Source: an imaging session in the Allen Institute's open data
# A patch of motor cortex that falls quiet while the mouse drinks

In this session a mouse earned water through the activity of one neuron in its motor cortex. Such experiments are designed to watch that neuron grow more active with learning. This one did not. It was no more active in the task than at rest, and it delivered water as quickly in the first trials as in the last. It succeeded because it was already busy and, during the task, seldom fell silent for long.

The most widespread change among the recorded cells came when the water arrived. Their activity fell by two thirds and stayed down for as long as the mouse kept licking, whether that took two seconds or five. Before the water, two small groups of cells worked side by side with little coupling between them. One contained the neuron that moved the water spout. The other was active while the spout approached, and had no control over it.

## The circuit and the task

Layer 2/3 of primary motor cortex is a network of excitatory pyramidal cells and inhibitory interneurons. It combines input from sensory cortex, frontal cortex and thalamus, and it drives the deeper neurons that project to the brainstem and spinal cord. Here 20 hand-picked cells near the top of this layer, 125 µm deep, were imaged about 19 times a second in a six-month-old female mouse. Her excitatory neurons made the calcium indicator GCaMP6s, which brightens when a cell fires and fades over a second or more. A "burst" below means a clear, fast rise in brightness, probably several spikes. ΔF/F is brightness above baseline, as a percentage of baseline.

One cell, the conditioned neuron, controlled a motorised spout. Each trial began with the spout withdrawing and a tone sounding. The brighter the neuron, the faster the spout stepped back towards the mouth. If it covered 6 mm within ten seconds, a lick released water. A blue light of undocumented purpose came on about two seconds later, and the next trial could start only after the neuron had been quiet for half a second.

The task ran for 91 trials in 20 minutes. About four minutes of rest before it and twelve minutes after it, the latter with flashes of light, serve for comparison. Three signal blackouts interrupted six trials and account for three of the seven misses. Of the 85 intact trials, 81 were rewarded. The mouse's earlier training is not documented, although she behaved like a practised animal.

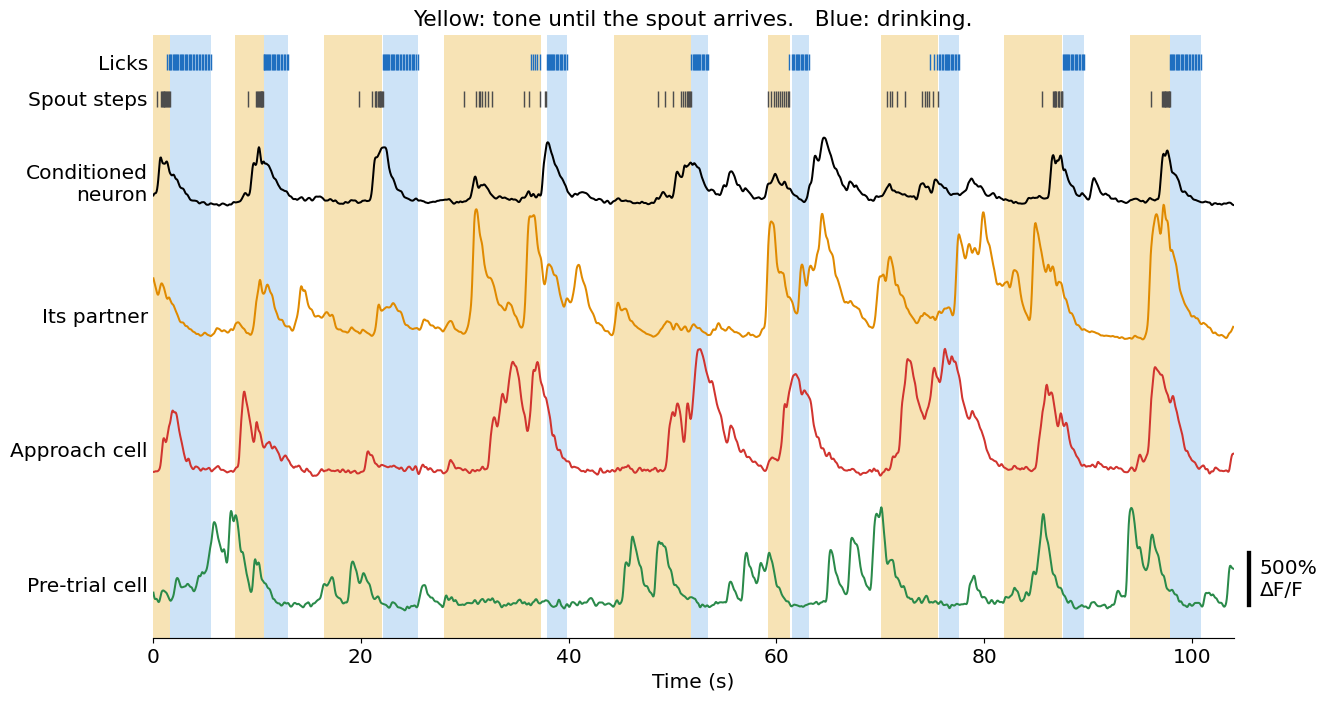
The figure shows nine consecutive trials late in the session, with four cells named for their behaviour. Bursts in the conditioned neuron bring the spout in with a rush, typically covering just over half the distance in the last second. During drinking, most traces are simply fading from earlier activity.

## Activity pauses until the last lick

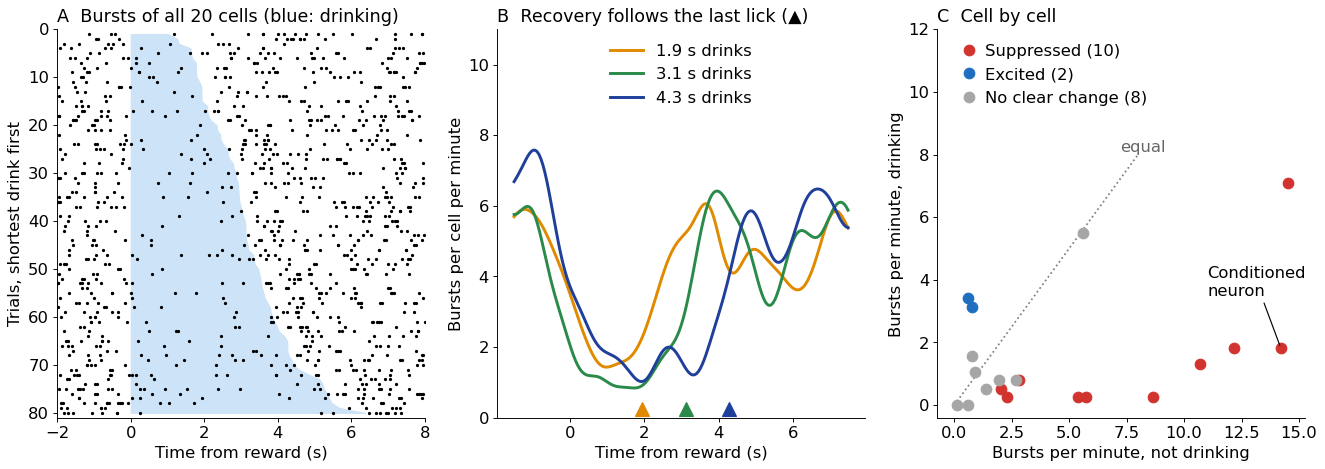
Outside drinking, the average cell produced 4.7 bursts a minute. From half a second after the reward until the last lick, it produced 1.6. That is also well below the resting rate of 3.6 to 4.2, so the cells did more than relax back to baseline. Ten of the 20 were individually suppressed, beyond what chance timing would give. The conditioned neuron fell from 14.2 bursts a minute to 1.8. Another cell burst 134 times during the task, but only once in nearly four minutes of accumulated drinking.

The mouse supplied a natural test of what sets the length of the pause. Her drinks lasted from 1.0 to 6.4 seconds, and their median halved from 4.2 to 2.1 seconds over the session, presumably as her thirst eased. A fixed after-effect of reward would end at the same time on every trial. Instead, recovery moved with the last lick (panels A and B). Between 2.5 and 4.5 seconds after the reward, cells burst 1.9 times a minute if the mouse was still drinking and 5.3 times if she had stopped. No such gap appeared in 5,000 reshufflings of drink lengths among neighbouring trials, so slow drift does not explain it.

Five cells were especially active in the second and a half after the tongue stopped. They included the one that was almost mute during drinking, which then reached nearly three times its average rate. Activity tied to the end of consumption has also been reported in a larger study of this task (Daie and colleagues, bioRxiv preprint, 2026, PMC12991118).

The blue light made little difference. Between trials, cells burst 5.1 times a minute with it on and 4.9 with it off, and the pause was established before it appeared. Brain movement is also an unlikely cause, since the tissue sat only about 0.6 µm from its usual depth during drinking. Whether the pause needs water, or only steady licking, is unclear. In 45 seconds of scattered, unrewarded licking between trials, the rate stayed at 4.0. In the 16 seconds when such licking was sustained it was 2.3, a figure that rests on only 12 bursts.

The likeliest explanation is that these cells are concerned with something the mouse stops doing when she drinks, such as moving her forelimbs or adjusting her posture. Rhythmic licking is generated in the brainstem and steered by the tongue and jaw regions of motor cortex, which probably lie outside this patch. While it runs, the patch may lose its excitatory input or be held down by local inhibition. Calcium signals from excitatory cells cannot distinguish the two.

## Two quiet cells prefer the pause

Two otherwise sparse cells went the opposite way (panel C). They rose from 0.6 and 0.8 bursts a minute to 3.4 and 3.1 during drinking. Together they placed 25 of their 46 bursts in the fifth of the session spent on it. Their presence shows that the pause is selective. It probably reaches beyond the chosen cells, however, since the background glow, which comes largely from surrounding axons and dendrites, dimmed by about 8%.

Neither cell was a dependable signal of reward. Each fired in only 12 of 81 drinks, and their preference was much weaker in the second half of the session. They may respond to an occasional mouth movement, or fire more easily when their busy neighbours stop recruiting inhibition. Both ideas are guesses.

At least five other cells showed no reliable change in bursting before the tone, at the tone, during the approach, during drinking or after it. All burst rarely, and two were nearly silent, so a weak preference could have been missed. Every frequently active cell was tied to some part of the trial.

## The conditioned neuron succeeds by seldom falling silent

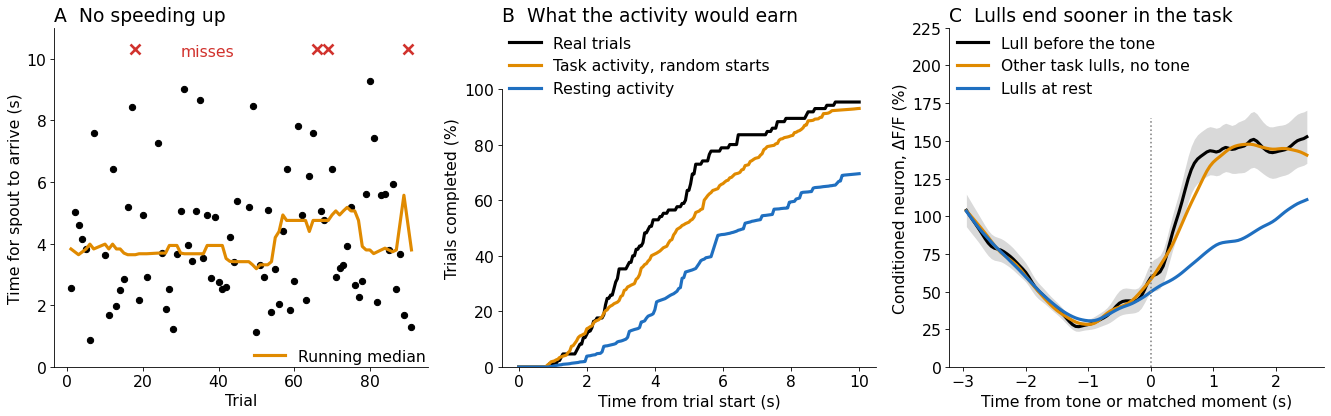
In the larger study, conditioned neurons roughly doubled their activity within 40 trials, and trials shortened by about 0.9 seconds. Nothing of the kind happened here. The spout's median arrival time was 4.0 seconds over the first 20 intact trials and 3.7 over the last 20, with no trend across the session (panel A). The neuron burst 19 times a minute within trials both early and late. Its peak brightness around the spout's arrival, if anything, shrank by about a quarter.

Nor did the task raise its overall activity. It was bright enough to move the spout for 54% of the task and 56% of the preceding rest. That raises the question of whether the mouse needed to do anything. Applying the spout's rules to the neuron's resting activity gives an estimate (panel B). Rest alone would have earned water on about 69% of trials, ranging from 56% to 79% across three rest periods, with a median time of 6.4 seconds. Real trials reached 95% and 3.8 seconds. Much of the success therefore came free, but not all of it.

The advantage lay in how evenly the activity was spread. At rest, silences longer than eight seconds took up 20% to 28% of the time, against 9% in the task. Precise timing mattered little. Had trials started at random quiet moments, the neuron's activity during the task would still have earned water on 93% of them, taking only about a second longer.

The cell did brighten between half a second and two seconds after the tone, by about 100 percentage points of ΔF/F. But trials began only when it was quiet, so a rebound was expected. Matching lulls elsewhere in the task, with no tone, were followed by almost the same rise, about 95, against about 45 at rest (panel C). Lulls ended sooner throughout the task, and the tone added little.

Much of the activity was wasted. About half of the neuron's bursts fell outside the period when they could move the spout. Its activity between trials held up 43 of 90 trial starts, costing 165 seconds in all.

The probable explanation is that the task kept the mouse alert or moving, and so kept up the cell's input through what would otherwise have been long quiet spells. With rewards arriving on almost every attempt, there was little failure to learn from. The session shows that a high success rate in a brain-computer interface need not mean that anything was learned that day.

## Its bursts may accompany an action

The conditioned neuron had one further distinction. When it was bright, the brain tissue was slightly displaced in depth, by about a micrometre for a large burst. The correlation was 0.46 during the task, whereas no other cell exceeded 0.25 in either direction. It was also present in all three rest periods, at 0.28 to 0.57, so the spout's motor did not cause it.

The displacement is unlikely to have created the signal. It peaked roughly half a second to two seconds after the cell's firing. The bursts reached about 400% ΔF/F and faded as calcium signals do, while nearly silent cells changed by only a few percent per micrometre.

A plausible reading is that this neuron fires with a body movement that slightly shifts the brain. Movement-related activity is widespread in the mouse brain and is particularly strong in motor regions (Nature Neuroscience, 2025, PMC12779545). On this view, the mouse drove the spout with an action she also made at rest, and suspended it to drink. No video was available to check this. A local change in blood volume could also move the tissue, and depth was judged from the images, which activity itself can bias.

## A separate group accompanies the approach

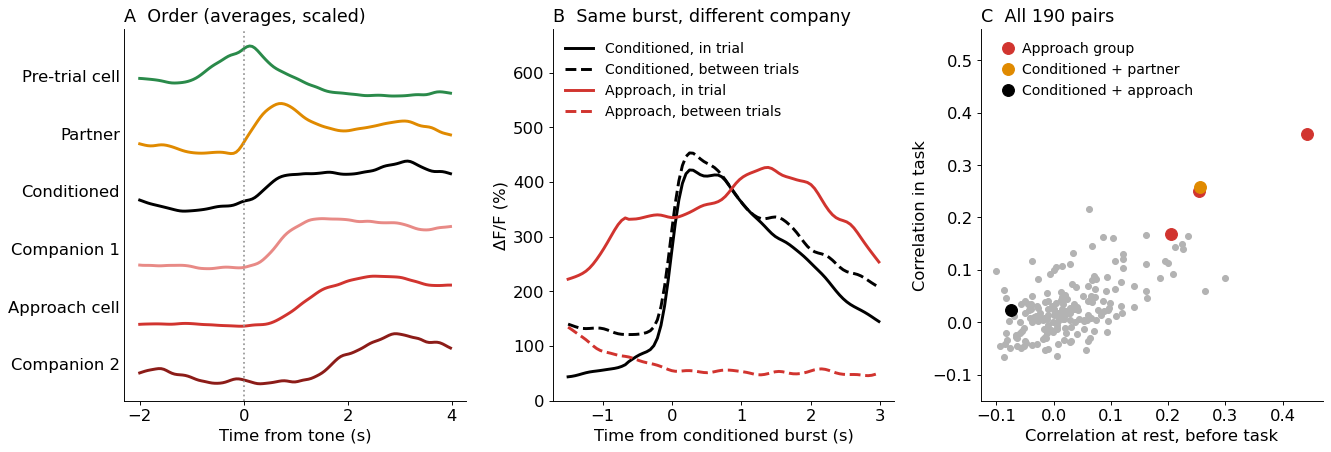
One other cell distinguished trials from the gaps between them much better than the conditioned neuron did. This approach cell burst 19 times a minute during trials and 3.8 times a minute between them. The conditioned neuron's rates were 18 and 12. The approach cell was active on 73 of 81 rewarded trials, typically starting 1.2 seconds after the tone. Its estimated firing roughly tripled as the spout went from far to near, then fell by half within about 0.6 seconds of the reward. Two companion cells followed a similar course less reliably, and one of them also fired after drinks.

It would be natural to suppose that this cell directly drives the conditioned neuron, or is driven by it. The evidence is against both. Within trials, their moment-to-moment activity was unrelated, with a correlation of −0.05. The conditioned neuron also produced equally large bursts with and without it (panel B). During 71 large bursts within trials, the approach cell averaged about 380% ΔF/F. During 42 equally large bursts between trials, it averaged about 50%.

Reward itself was unnecessary, since the approach cell fired strongly on two of the four intact missed trials. On the other two, the spout barely moved and the cell stayed silent. It also fired during unrewarded licking, at about 11 bursts a minute, although that figure rests on only eight bursts. During real drinking it fell to 1.3.

The best guess is that this group reflects getting ready to collect water, perhaps leaning or reaching with the tongue as the spout nears. Licks that fell short of the spout would not have registered. The approach cell's activity went with small sideways shifts of the brain, which fits such a movement. Sensing the spout and expecting water remain alternatives, because all three happen together.

## Cells come on in a loose order, beginning before the tone

On average the cells came on in a sequence lasting more than two seconds (panel A). The conditioned neuron's partner, the cell most correlated with it, reached half of its rise 0.2 seconds after the tone. The conditioned neuron followed at 0.6 seconds, one companion at 0.7, the approach cell at 1.2 and the other companion at about 1.8. Odd and even trials gave the same order. The conditioned neuron owes its place largely to the rebound from its enforced lull, whereas the other four rises were specific to the start of a trial. Several quiet cells also showed a small, almost immediate rise, which may come from surrounding axons and dendrites.

Single trials did not behave like a relay. The conditioned neuron's first burst preceded the approach cell's on 36 trials and followed it on 30. The size of the partner's early response said little about the conditioned neuron's, with a correlation of 0.16 that could be chance. Separate inputs with different delays would explain this better than each cell triggering the next.

The pre-trial cell came earliest, on about two trials in five. Its rate roughly doubled to 26 bursts a minute in the last second before the trial and dropped to 3 shortly after the tone. Its rise appeared even across 34 trials whose start had been delayed by more than a second. It also picked up after the conditioned neuron's other lulls, but to less than half that level. Stronger activity went weakly with faster trials (correlation −0.22, at the edge of significance). This resembles the preparatory activity that Daie and colleagues link to shorter trials and to changes in local connections.

There is a reason for caution. The rise began about a second before the tone, close to when the apparatus ended the previous trial. The cell may have been responding to some unlogged sign from the equipment that a trial was coming, rather than to an internal estimate of time.

## The partnerships predate the task

Most pairs of cells were nearly independent, with an average correlation of 0.03. The few strong partnerships were already present before the first trial (panel C). The approach cell and its closest companion correlated at 0.44 during that rest and 0.36 in the task. The conditioned neuron and its partner correlated at 0.26 in both. Across all 190 pairs, the resting pattern matched the task pattern with a correlation of 0.67. Leaving out the drinking periods hardly changed the task pattern, so the shared pause did not produce it. The two groups were not always separate, however. In the last rest period, the conditioned neuron and the approach cell correlated at 0.24.

How much each cell was used also changed. The approach cell already burst 6 to 7 times a minute in the rest before the task, and averaged 8.8 during it. It fell to 1.0 and 3.2 in the two later rest periods, perhaps because the mouse was no longer thirsty. Its companions also subsided. Another cell fell from 9.6 bursts a minute before the task to 1.9 during it, then gave 6.2 immediately afterwards and about 3 later. The conditioned neuron stayed between 10 and 12 throughout.

Shared inputs or existing connections probably define these groups, and the animal's behaviour probably determines which is active. Twenty selected cells in one mouse cannot show how common this arrangement is, or exclude learning among the many cells not recorded. Within this sample, the cells active in the task fired in partnerships that already existed, and were largely set aside for the length of each drink.

